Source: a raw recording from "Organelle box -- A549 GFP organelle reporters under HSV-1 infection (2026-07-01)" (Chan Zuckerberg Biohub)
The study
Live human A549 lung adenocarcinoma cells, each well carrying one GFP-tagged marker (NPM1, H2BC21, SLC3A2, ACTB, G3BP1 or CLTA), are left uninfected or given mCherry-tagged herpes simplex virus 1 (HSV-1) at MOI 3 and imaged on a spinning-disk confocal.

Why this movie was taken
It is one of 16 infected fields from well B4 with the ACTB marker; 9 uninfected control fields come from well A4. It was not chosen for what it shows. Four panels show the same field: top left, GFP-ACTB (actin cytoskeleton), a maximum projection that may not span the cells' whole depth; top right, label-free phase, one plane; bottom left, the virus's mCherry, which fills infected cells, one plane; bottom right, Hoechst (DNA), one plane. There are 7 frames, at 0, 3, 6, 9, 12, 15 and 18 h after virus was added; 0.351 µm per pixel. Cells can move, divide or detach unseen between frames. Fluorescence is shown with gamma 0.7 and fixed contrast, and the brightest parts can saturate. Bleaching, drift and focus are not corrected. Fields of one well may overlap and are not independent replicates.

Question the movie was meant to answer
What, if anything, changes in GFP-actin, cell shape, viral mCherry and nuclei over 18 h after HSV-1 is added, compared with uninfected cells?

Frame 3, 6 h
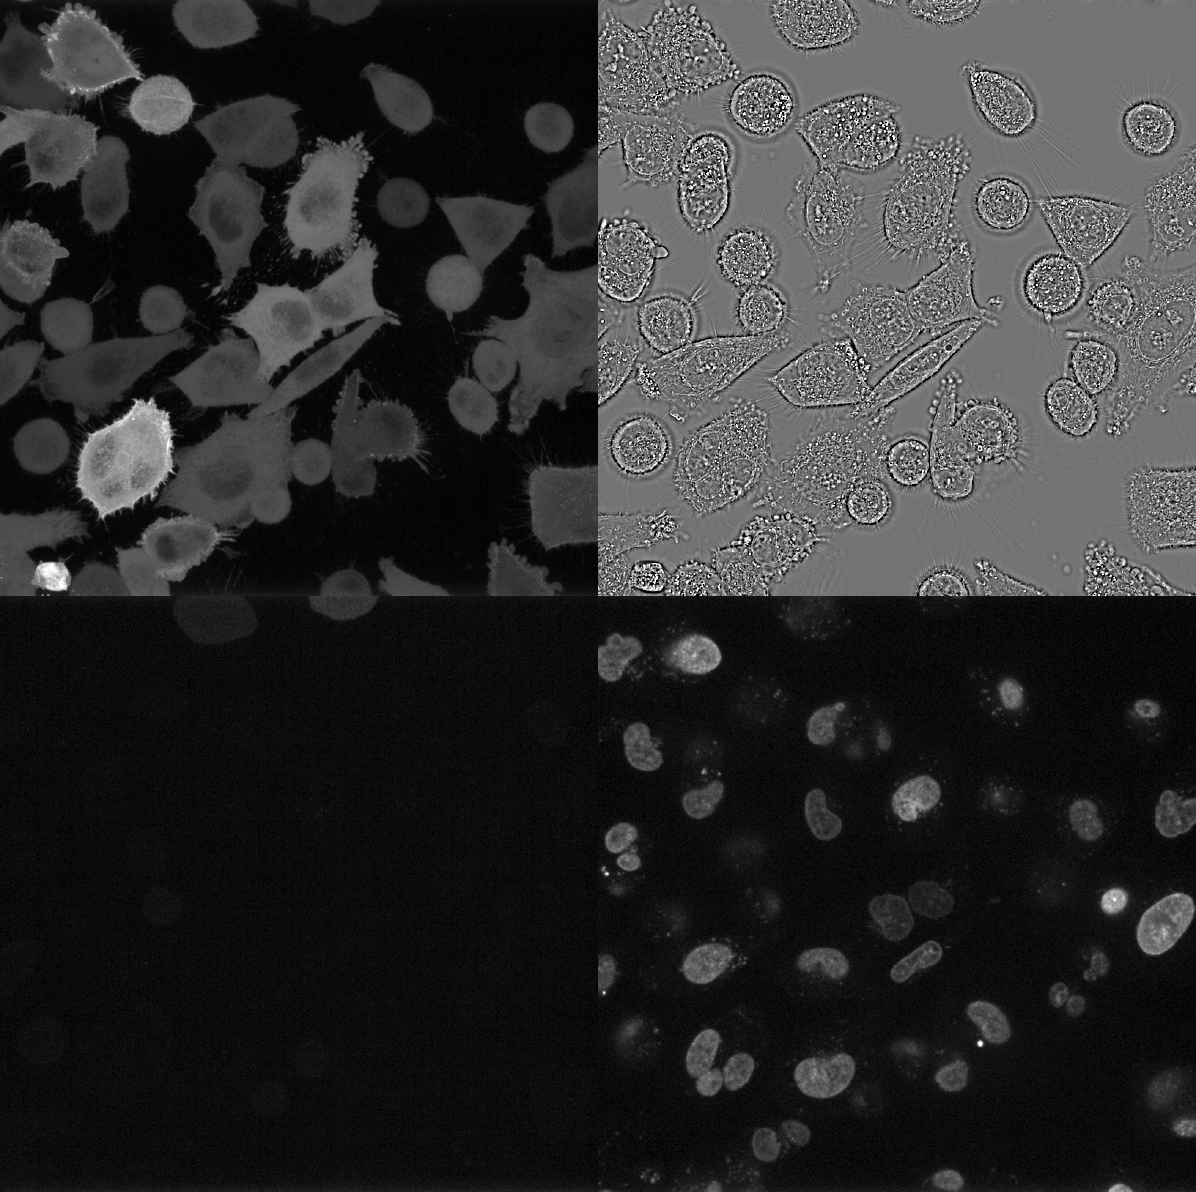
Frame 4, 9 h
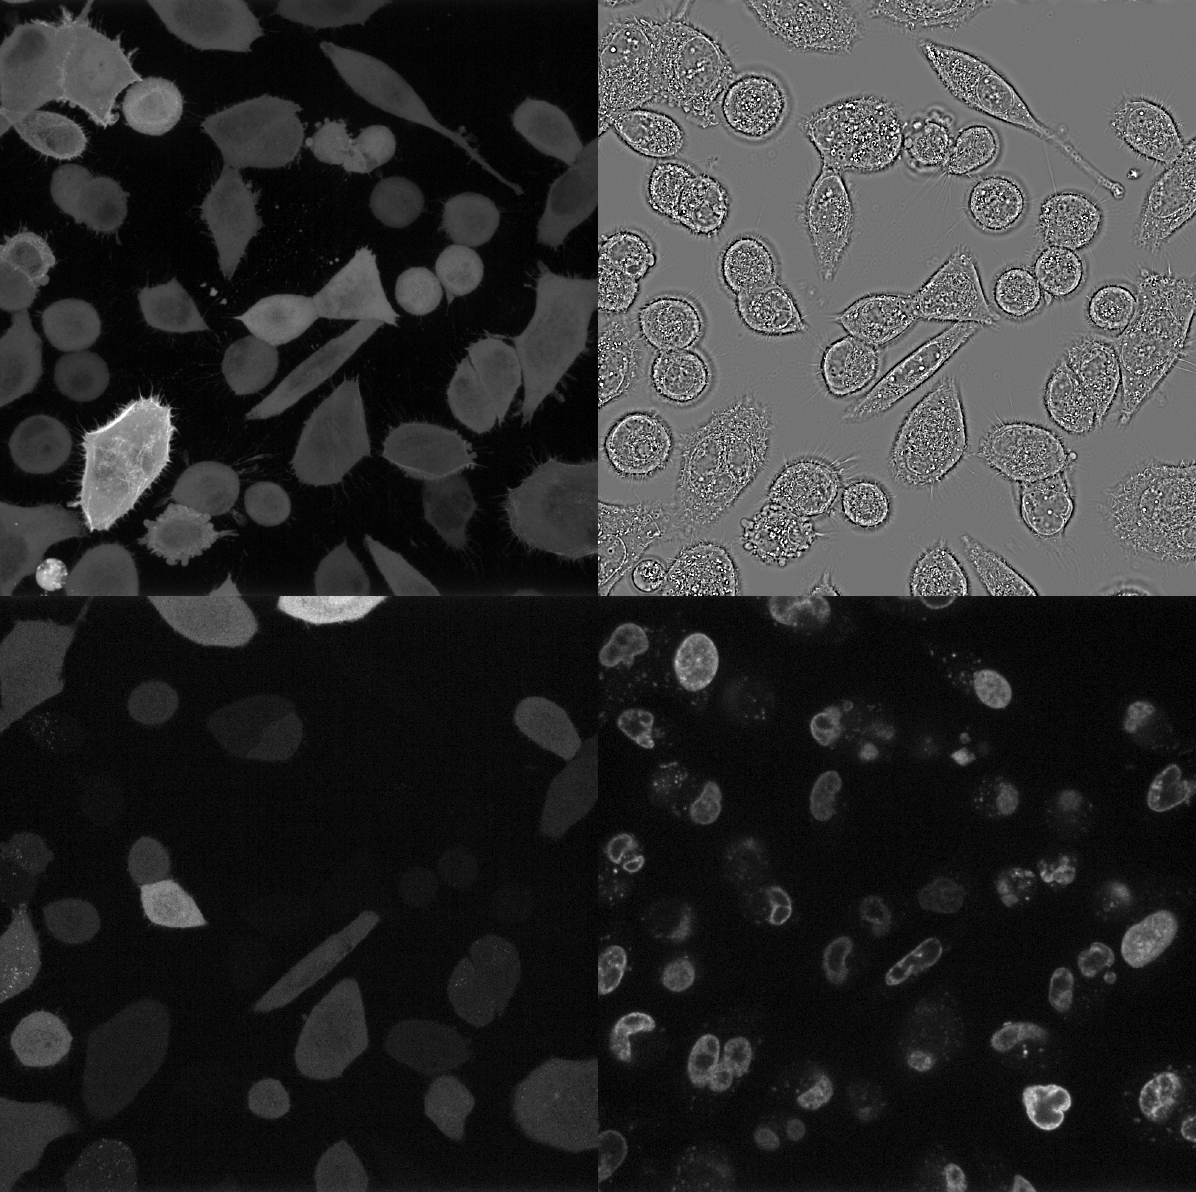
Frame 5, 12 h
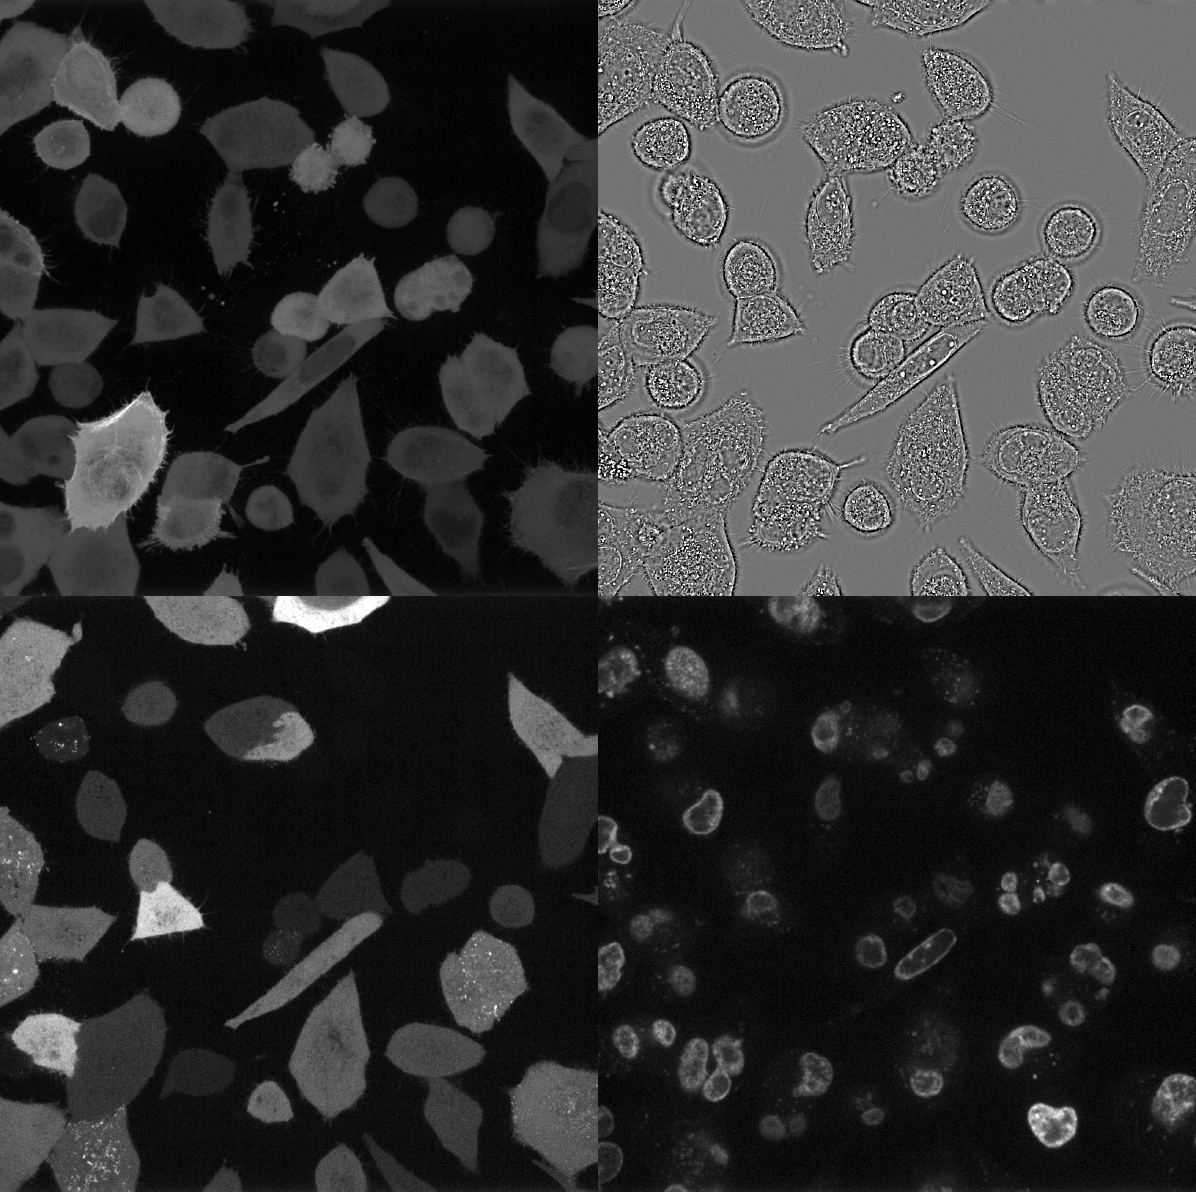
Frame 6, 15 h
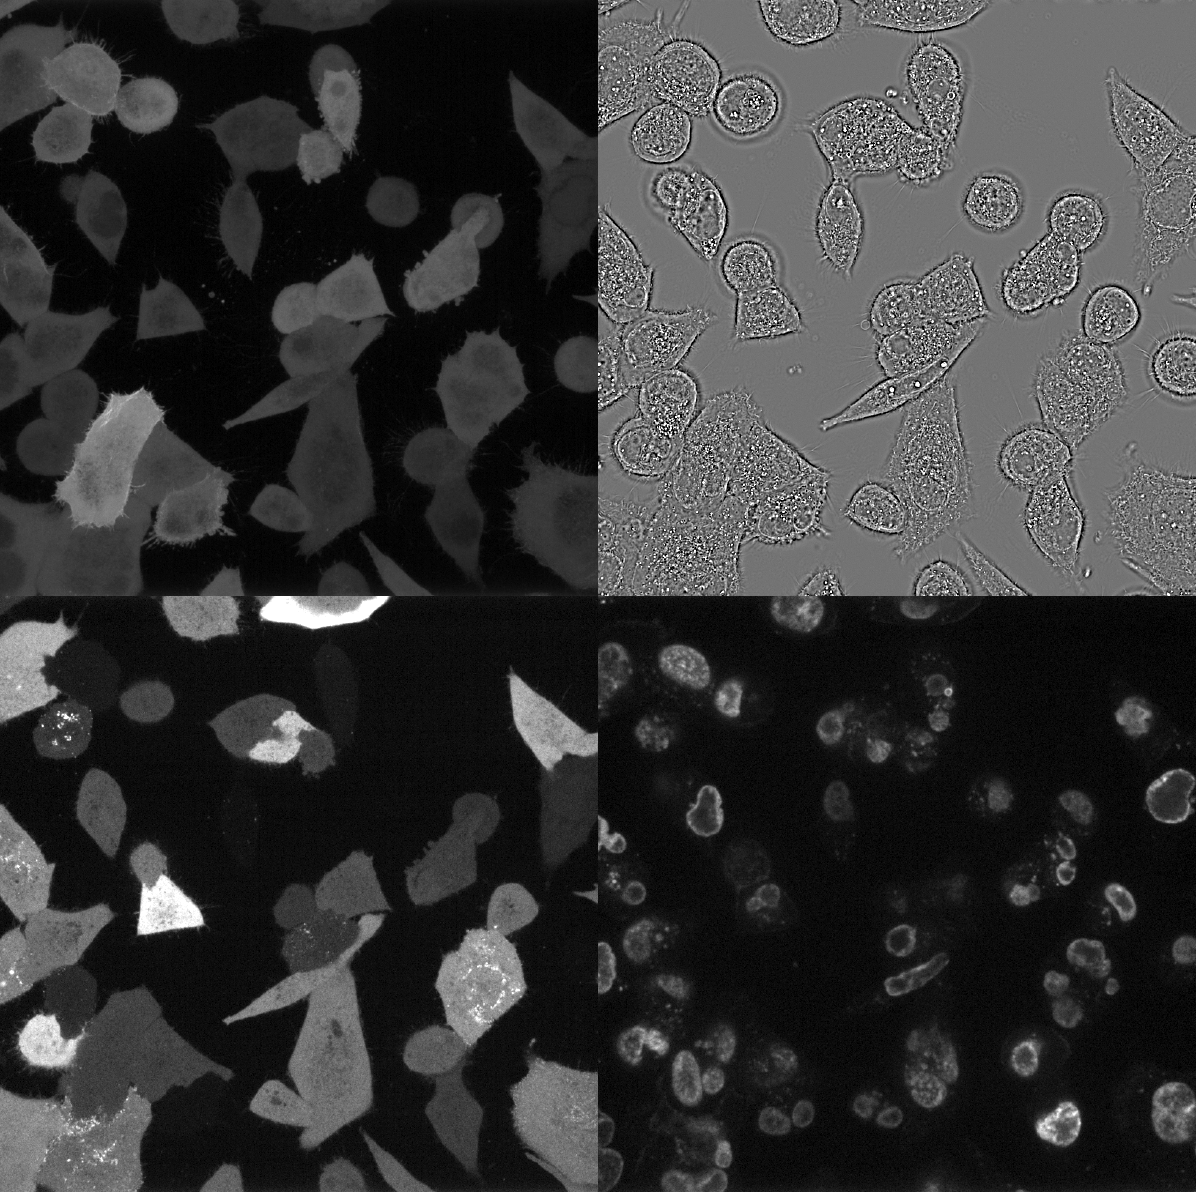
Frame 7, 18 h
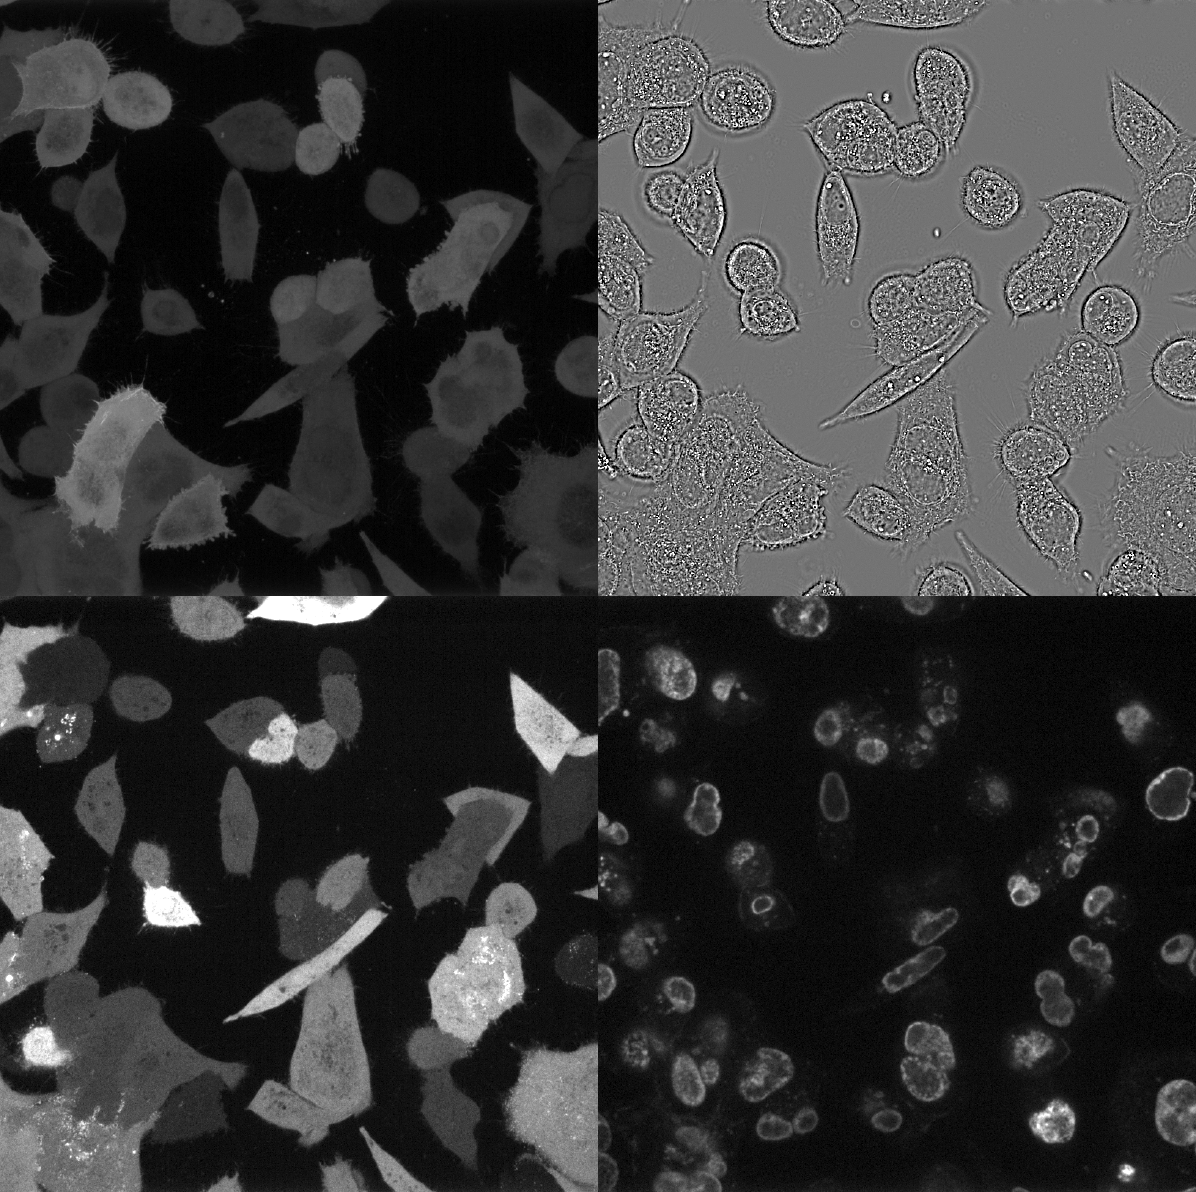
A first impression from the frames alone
Reporter-positive cells respread after rounding. Frames: several positive cells that were round at 9 h are polygons at 12 h. A positive round cell at 15 h has become a broad apron around the merged pair by 18 h, while other positive cells round up and total cover stays near 47%. Inference: steady cover hides two-way exchange between round and spread states, so infected cells can still build adhesions and protrusions late in infection. HSV-1 rounding is often treated as one-way cytopathic effect.

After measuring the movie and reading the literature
Some herpes-infected cells round up, then flatten again
In one movie of lung cells given herpes simplex virus, 5 of 11 cells that were balls at 9 hours had flattened again by 18 hours while the virus's red marker rose, and 6 of 11 stayed round, so early rounding is not always the end state.

What is missing comes first. Whether HSV-1 causes respreading needs a mock-inoculated well, a replication-blocked well and tracking every few minutes; whether cells rebuild adhesions needs an adhesion marker. None exists here. What follows is behaviour, without a cause.

The monolayer opens between 3 and 6 h, cover falling from 82 to 56 %, then holds at 50-52 % from 9 to 18 h. Inside that flat total some cells change shape. Of 11 round or compact cells at 9 h, leaving out a bright pair that may be sisters, 5 had spread by 18 h and 6 stayed round (by eye). Cell G went from a ball (293 µm², circularity 0.92) to a polygon (425 µm², 0.72) in one interval as its mCherry rose from 36 to 93; M, F and, more modestly, A followed, while round cell J hardly changed under the same measurement. C became an apron around the pair; its measured area fell because the pair covers it, so C rests on phase and mCherry images. C and M made a full round trip: spread at 6 h, compact at 9 h, spread later. Example cells P, Q and R in B4_1 and B4_13 did the same. B4_5 shows no clear case.

The reader's wording, that positive cells respread, needs narrowing. Five of the 11 were positive at 9 h and only 2 of them spread; of the 6 at background, 3 spread and became positive on the way. Reporter level at 9 h therefore did not predict spreading, and the brightest cell, H, stayed round. Rounding the other way in this field is one clear, reporter-negative example, so "two-way exchange" is not a measured rate.

Division explains little. A, C, F and P stayed compact in two or more frames with an interphase-like nucleus; Q and R were round in only one frame and are less secure. The controls showed no sustained rounding, but they never rounded, so recovery from a well-wide insult remains a serious rival.

Projection or excerpting is an unlikely source. GFP is a maximum projection, but single-plane phase shows the same outlines. Single-plane mCherry can exaggerate C's jump. Sampling at 3 h could hide swaps of cells, and all infected fields come from one well.

The closest opened paper, PMC6249643, reports shrink-and-recover cycles for vaccinia and only progressive damage for HSV-1. Ten searches of open titles and abstracts found no HSV-1 respreading. What is left as new is small: a minority of round HSV-1-exposed A549 cells flatten again as the viral reporter rises.

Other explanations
1) Different cells moved in: about 7 % overall, about 20 % for C (mCherry 45 to 112 in one 3 h gap). Tested only at 3 h spacing.
2) Mitotic exit: plausible for the bright pair (one ball at 6 h, two equal balls at 9 h), which is excluded; not fully excluded for Q and R. The bright-Hoechst count (0-1 per infected field from 6 h; 0-10 in controls) is weak evidence: Hoechst dims with time, and in controls many bright objects are debris or dead nuclei rather than mitoses.
3) Recovery from a well-wide insult (inoculum, handling, light, medium) that infected cells happen to show: about 30 %. For: rounding preceded visible mCherry; 3 of the 5 respreaders were reporter-negative when round at 9 h; being reporter-positive did not predict spreading (2 of 5 versus 3 of 6). Against: cells not given virus show no such phase, but they are in another well. Not testable here.
4) Draping over or between neighbours, or fusion: about 20 % for C, F and M. A also touches a large neighbour from 15 h. G, P and Q extend over open substrate.
5) Focus, projection or single plane: about 5 % for the shape change; likely part of C's mCherry jump.
6) Abortive infection with recovery: disfavoured, since mCherry rises and nuclei become rim-stained.

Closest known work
Nearest opened: PMC6249643 (passages read). Holotomography of VACV, HSV-1 and rhinovirus; shrinkage and recovery cycles in VACV-infected cells, and it cites early rounding and late flattening for VACV. For HSV-1 in HeLa, CPE from 8-10 h and surface roughening at 16 h. Same: reversible shape change in a lytic infection. Differs: the reversal is VACV, not HSV-1. Left as new: the same kind of reversal in a minority (5 of 11) of HSV-1-exposed A549 cells.
PMC2794559 (passages read): VACV-infected cells contract, then migrate, F11/RhoA-dependent. Same sequence of contraction then motility; a poxvirus.
PMC5215335 (passages read): HSV-1 pUL7-pUL51 at focal adhesions delays rounding; fixed cells, no respreading in the passages read.
PMC10317221 (passages read): HSV-1 CPE as rounding; no reversal in the passages read.
PMC5676043 (passages read): tracked HSV-1-infected cells, with motility and roundness as predictors; no respreading in the passages read.
PMC8310316, PMC9262197: passages read, no respreading. PMC13431605: no match for the words sought.
Recalled lead, not found: polarised migration of HSV-infected keratinocytes.

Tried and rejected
Automatic watershed merged touching cells. Colour-tolerance growing leaked and crashed. Circle-limited masks clipped spread cells. A random walker with manual seeds was used (after an argument error); its leaked masks (Q and R at 18 h) and C's covered 18 h mask were discarded. Steady cover was set aside as a test of exchange. The bright pair was excluded.
Corrected from the first version of this report: "about 7 of 13" included the pair and is now 5 of 11; A does touch a neighbour and is not an example on bare glass; "compact 3-6 h or more" does not hold for Q and R; the second control has now been viewed.
No transition rate was measured.

